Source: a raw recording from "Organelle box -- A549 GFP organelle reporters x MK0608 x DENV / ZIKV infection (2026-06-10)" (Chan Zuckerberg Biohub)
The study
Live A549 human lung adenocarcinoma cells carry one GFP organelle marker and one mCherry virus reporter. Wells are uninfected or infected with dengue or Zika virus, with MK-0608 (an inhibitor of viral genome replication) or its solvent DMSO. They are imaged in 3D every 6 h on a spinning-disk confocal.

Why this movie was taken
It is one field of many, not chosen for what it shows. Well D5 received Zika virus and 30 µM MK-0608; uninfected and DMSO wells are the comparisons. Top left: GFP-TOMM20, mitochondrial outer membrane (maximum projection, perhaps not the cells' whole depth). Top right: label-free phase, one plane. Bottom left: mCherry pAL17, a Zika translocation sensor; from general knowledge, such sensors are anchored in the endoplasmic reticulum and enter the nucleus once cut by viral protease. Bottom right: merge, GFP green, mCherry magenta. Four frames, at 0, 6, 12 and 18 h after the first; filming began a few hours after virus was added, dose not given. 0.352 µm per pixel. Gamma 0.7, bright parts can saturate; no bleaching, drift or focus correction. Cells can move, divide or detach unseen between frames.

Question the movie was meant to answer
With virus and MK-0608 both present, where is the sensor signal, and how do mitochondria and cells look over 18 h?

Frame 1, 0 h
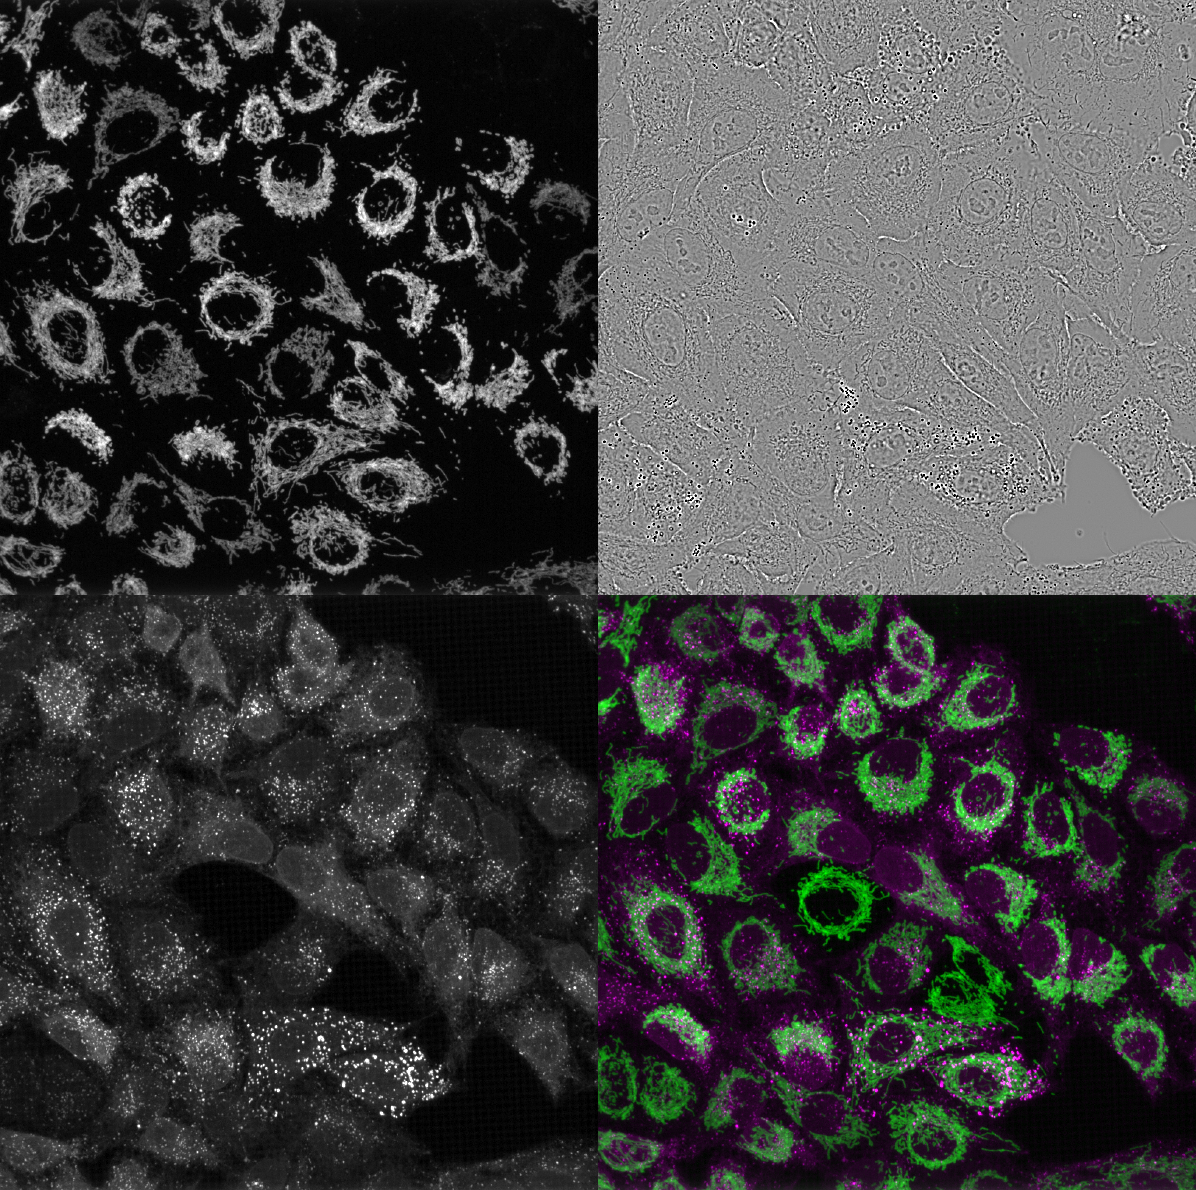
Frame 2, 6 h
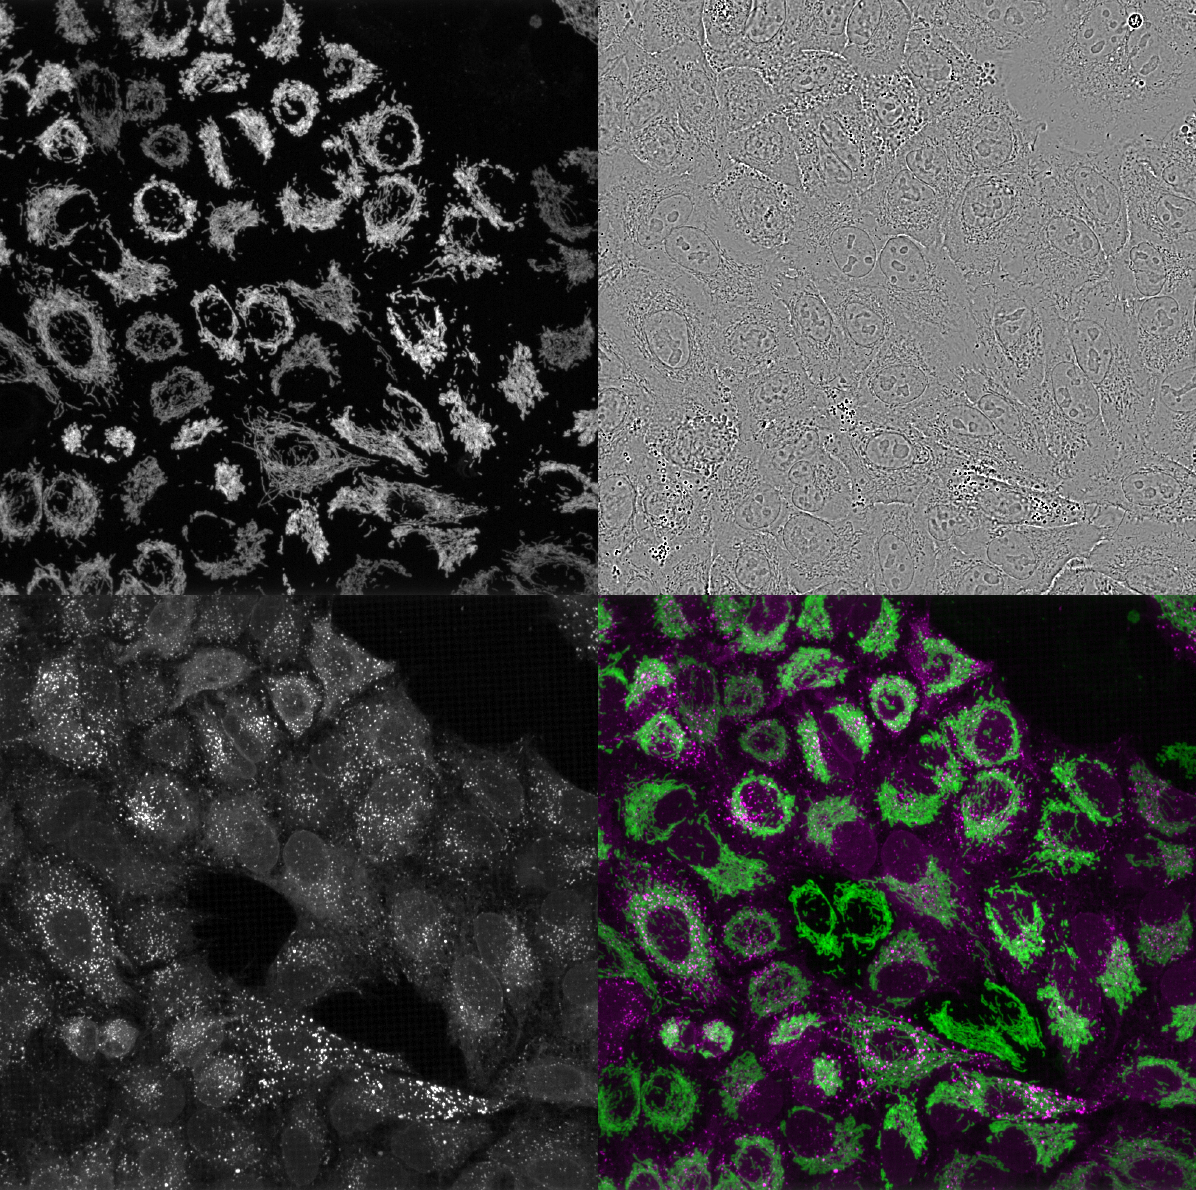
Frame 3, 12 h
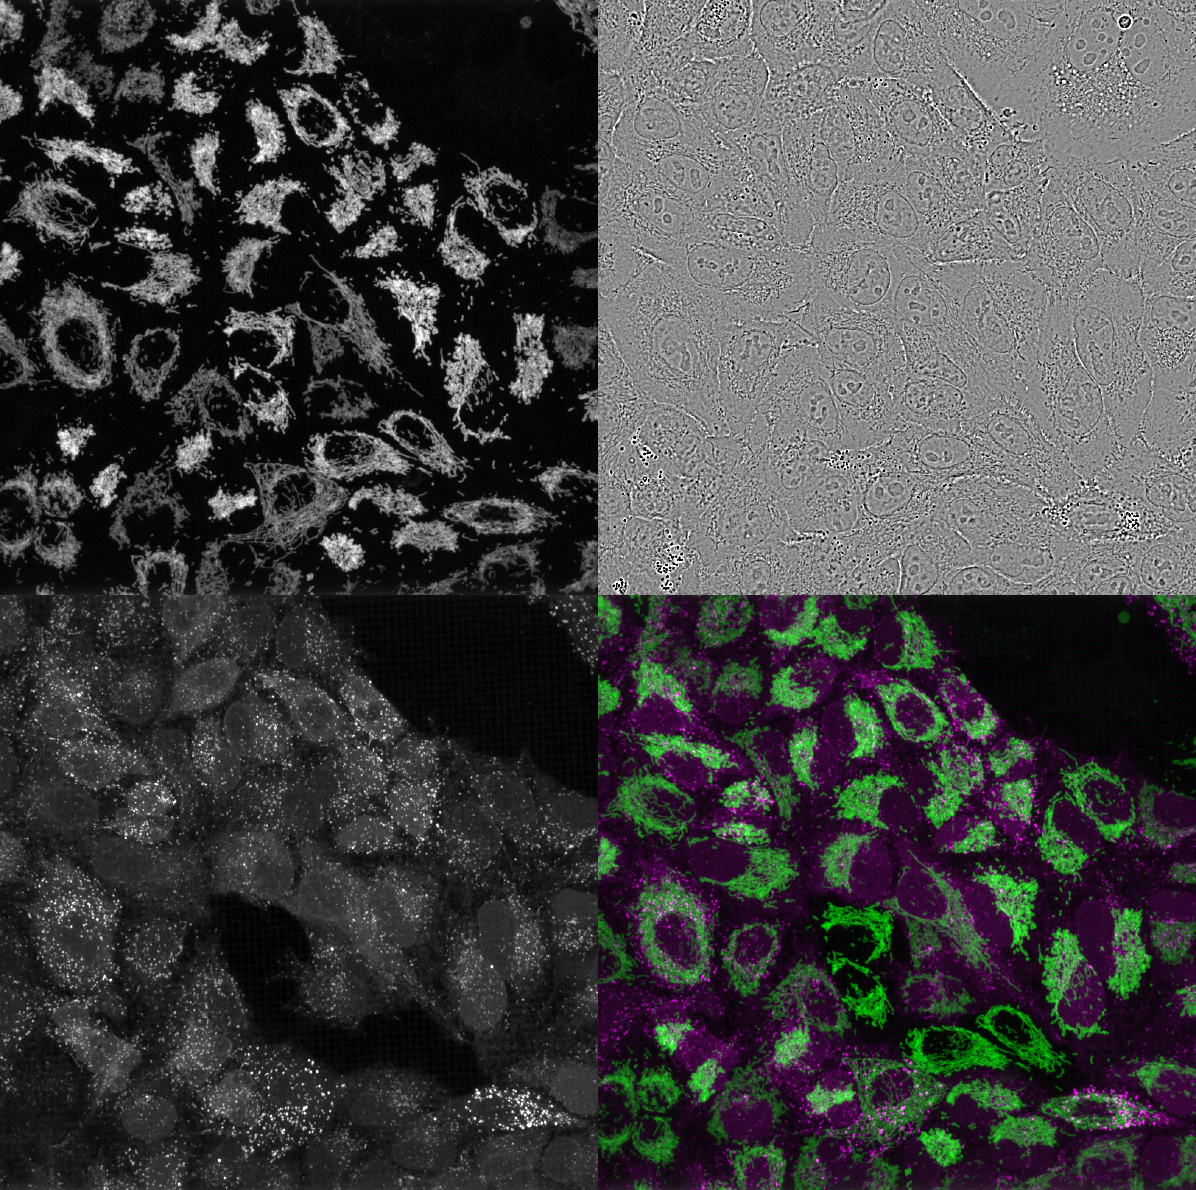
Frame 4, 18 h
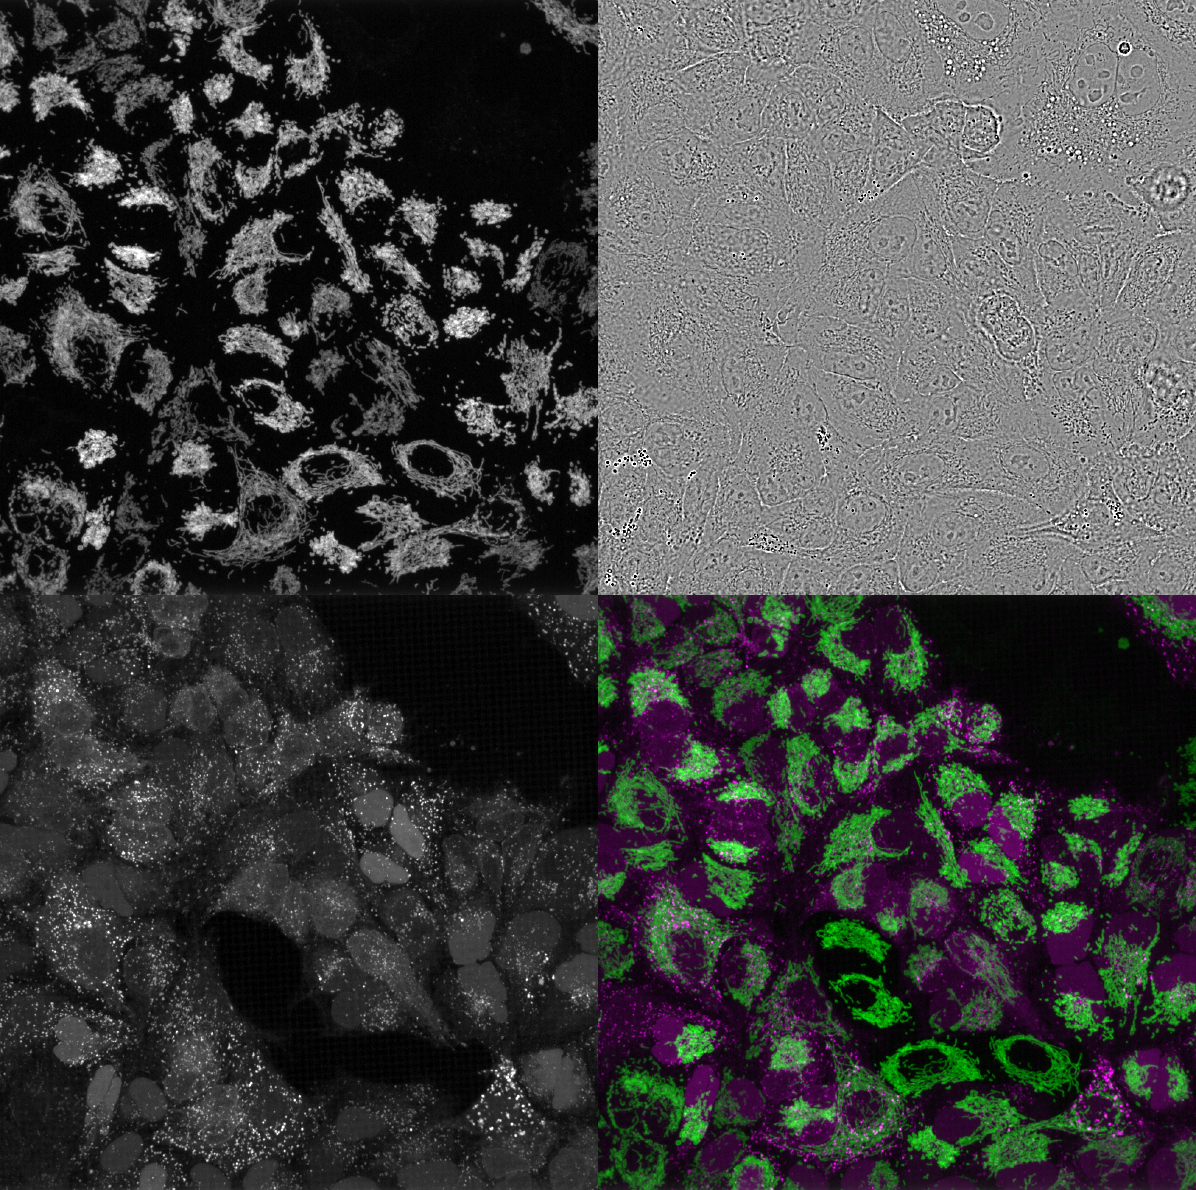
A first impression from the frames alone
Viral protease signal appears late and within one 6 h window despite MK-0608. The frames show sensor as haze and puncta through 12 h, then clear nuclear filling in at least a dozen cells at 18 h. The notes count 1 filled nucleus at 12 h and 13 at 18 h, against more than 30 and about 40 in DMSO Zika fields. A nucleoside inhibitor of genome copying does not stop incoming genomes being translated. If that early translation were the protease source, some cells might be expected to cross threshold earlier and more gradually. A late, bunched onset fits slow residual replication, second-round infection from a few escaping cells, or fading drug potency. These readings have different consequences for how the sensor reports an inhibitor.

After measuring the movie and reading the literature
Zika sensor switches on late despite the drug
In three fields of one well given Zika virus plus a drug that blocks copying of the viral genome, a sensor of viral protease lit up nuclei almost only at the last time point, later and in fewer cells than in one undrugged field; the cause was not tested, but incomplete inhibition at this dose would be expected to look like this.

What cannot be tested comes first: there is no viral RNA, dsRNA or NS3 stain, no dose series, no second well and only one DMSO field opened. The timing is seen; the cause is inferred.

The sensor is anchored outside the nucleus until viral protease cuts it, so an evenly filled nucleus marks protease past a threshold (general knowledge). In the main field mCherry stays as haze, nuclear rims and puncta through 12 h; at 18 h many nuclei are filled. A strict detector counts 0, 0, 0, 9, and 17 of 40 hand-placed nuclei pass at 18 h against 3 of 33 at 12 h. The observation is real.

Late filling repeats in both other drug fields of the same well (0,0,0,5 and 0,0,2,8) and is absent from two uninfected fields, one with the drug. Filling uninfected cells late would have refuted the finding; that did not happen, apart from one hit in one frame at looser settings. 'Within one window' needs narrowing: in D5_13 two nuclei were already filled at 12 h.

The undrugged field goes 0, 2, 19, 34. It is as bunched as the drug fields, so bunching does not tell residual copying from slow translation of incoming genomes. The delay does carry information. Scaling the DMSO curve to the 22 drug-field nuclei predicts 12.3 at 12 h; 2 were seen, and five other rule sets agree. Against this, D5_13 alone is not significant at strict settings (2 versus 4.5, P 0.11), and a lower virus dose per cell in well D5 could also delay onset.

Incomplete inhibition is the likeliest cause. In Vero cells the same compound lowers Zika RNA by 1.7 log at 22 uM and 3.9 log at 45 uM or above, so slow residual copying at 30 uM is unsurprising, though that paper saw antigen nearly blocked at 11 uM. Second-round infection is unlikely because early-filled producer cells are nearly absent. Translation without copying, or fading or late drug, stays open.

Could processing have made it? Whether the mCherry panel is a projection or a plane is not stated. A projection could lay haze over a nucleus, and a focus change could alter levels, but all movies share the same layout and fixed contrast, filled and unfilled nuclei share a frame, mean mCherry is steady, and uninfected fields show none. Six-hour frames do create apparent bunching.

The nearest opened papers are PMC9640912 (live ER-anchored sensor, dengue, from about 8 h) and PMC4862633 (this drug on Zika). What is left as new is a per-cell delay with both together, in one well: an assay note, not new biology.

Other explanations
1. Protease from translation of incoming genomes alone, with slow build-up of stable cleaved reporter: about 12%. Not excluded. The first reader's argument that bunching speaks against it fails: the undrugged field bunches too (2 to 19 of a final 34 in one 6 h step), and 6 h sampling cannot resolve graded onset.
2. Second-round infection from a few escaping cells: about 5%. Against: first-round producers should fill earlier, but strict counts over three drug fields are 0 at 0 and 6 h and 2 at 12 h. Producers out of view are not excluded.
3. Fading drug, or drug added after copying began: about 8%. Timing is not in the record. A published study shows potency lost when 7DMA is added after about 10 h.
4. Less virus per cell in well D5, giving fewer and later cells: about 8%. Fewer cells with normal timing is disfavoured (2 seen, 12.3 expected), but a lower dose per cell could itself delay onset; there is no second well.
5. Toxicity, nuclear leakage, focus or projection artefact: about 2%. Strict counts are 0 in uninfected+MK.

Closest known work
PMC4862633, nearest for the drug (opened in passages): 7DMA inhibits Zika in Vero cells with EC50 about 10-20 uM by CPE or yield and 1.3 uM by plaque; intracellular RNA production starts 10-12 h after infection. Same: virus and drug. Differs: bulk RNA, antigen and CPE, no single-cell protease sensor, no A549.
PMC9640912, nearest for the sensor (opened in passages): ER-anchored protease-cleaved reporter (FlavER); nuclear signal from about 8 h after dengue infection in live U2OS cells, none in mock; it also responds to Zika infection. It reports a linear rise once under way, at 20 min sampling. Same: sensor principle. Differs: no polymerase inhibitor in the passages read.
PMC5697845 (search abstract only): NS3-triggered nuclear translocation biosensor for dengue; different design.
Left as new: per-cell delayed sensor onset under this inhibitor in A549, in one well.

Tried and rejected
- First detector (opening plus contrast) took perinuclear haze for filled nuclei (up to 13 in an uninfected frame); replaced.
- Second detector: zero hits in eight uninfected frames at strict settings while finding 34 in the DMSO 18 h frame. It misses weak or puncta-covered nuclei, so counts are minima. Rules were chosen after seeing the movies; six rule sets were therefore compared.
- Gradual sub-threshold rise at 12 h, hand-placed nuclei: not found (p = 0.39), and 12 h nuclei do not differ from uninfected+MK at 18 h (p = 0.42). But this measure is weak: it also fails to separate the DMSO field at 6 h from the main movie at 0 h (p = 0.44), so a small early rise is not excluded.
- Tracing the bright trio back to 12 h: identities cannot be linked over 6 h.
- A second DMSO field was not opened (five-movie limit).

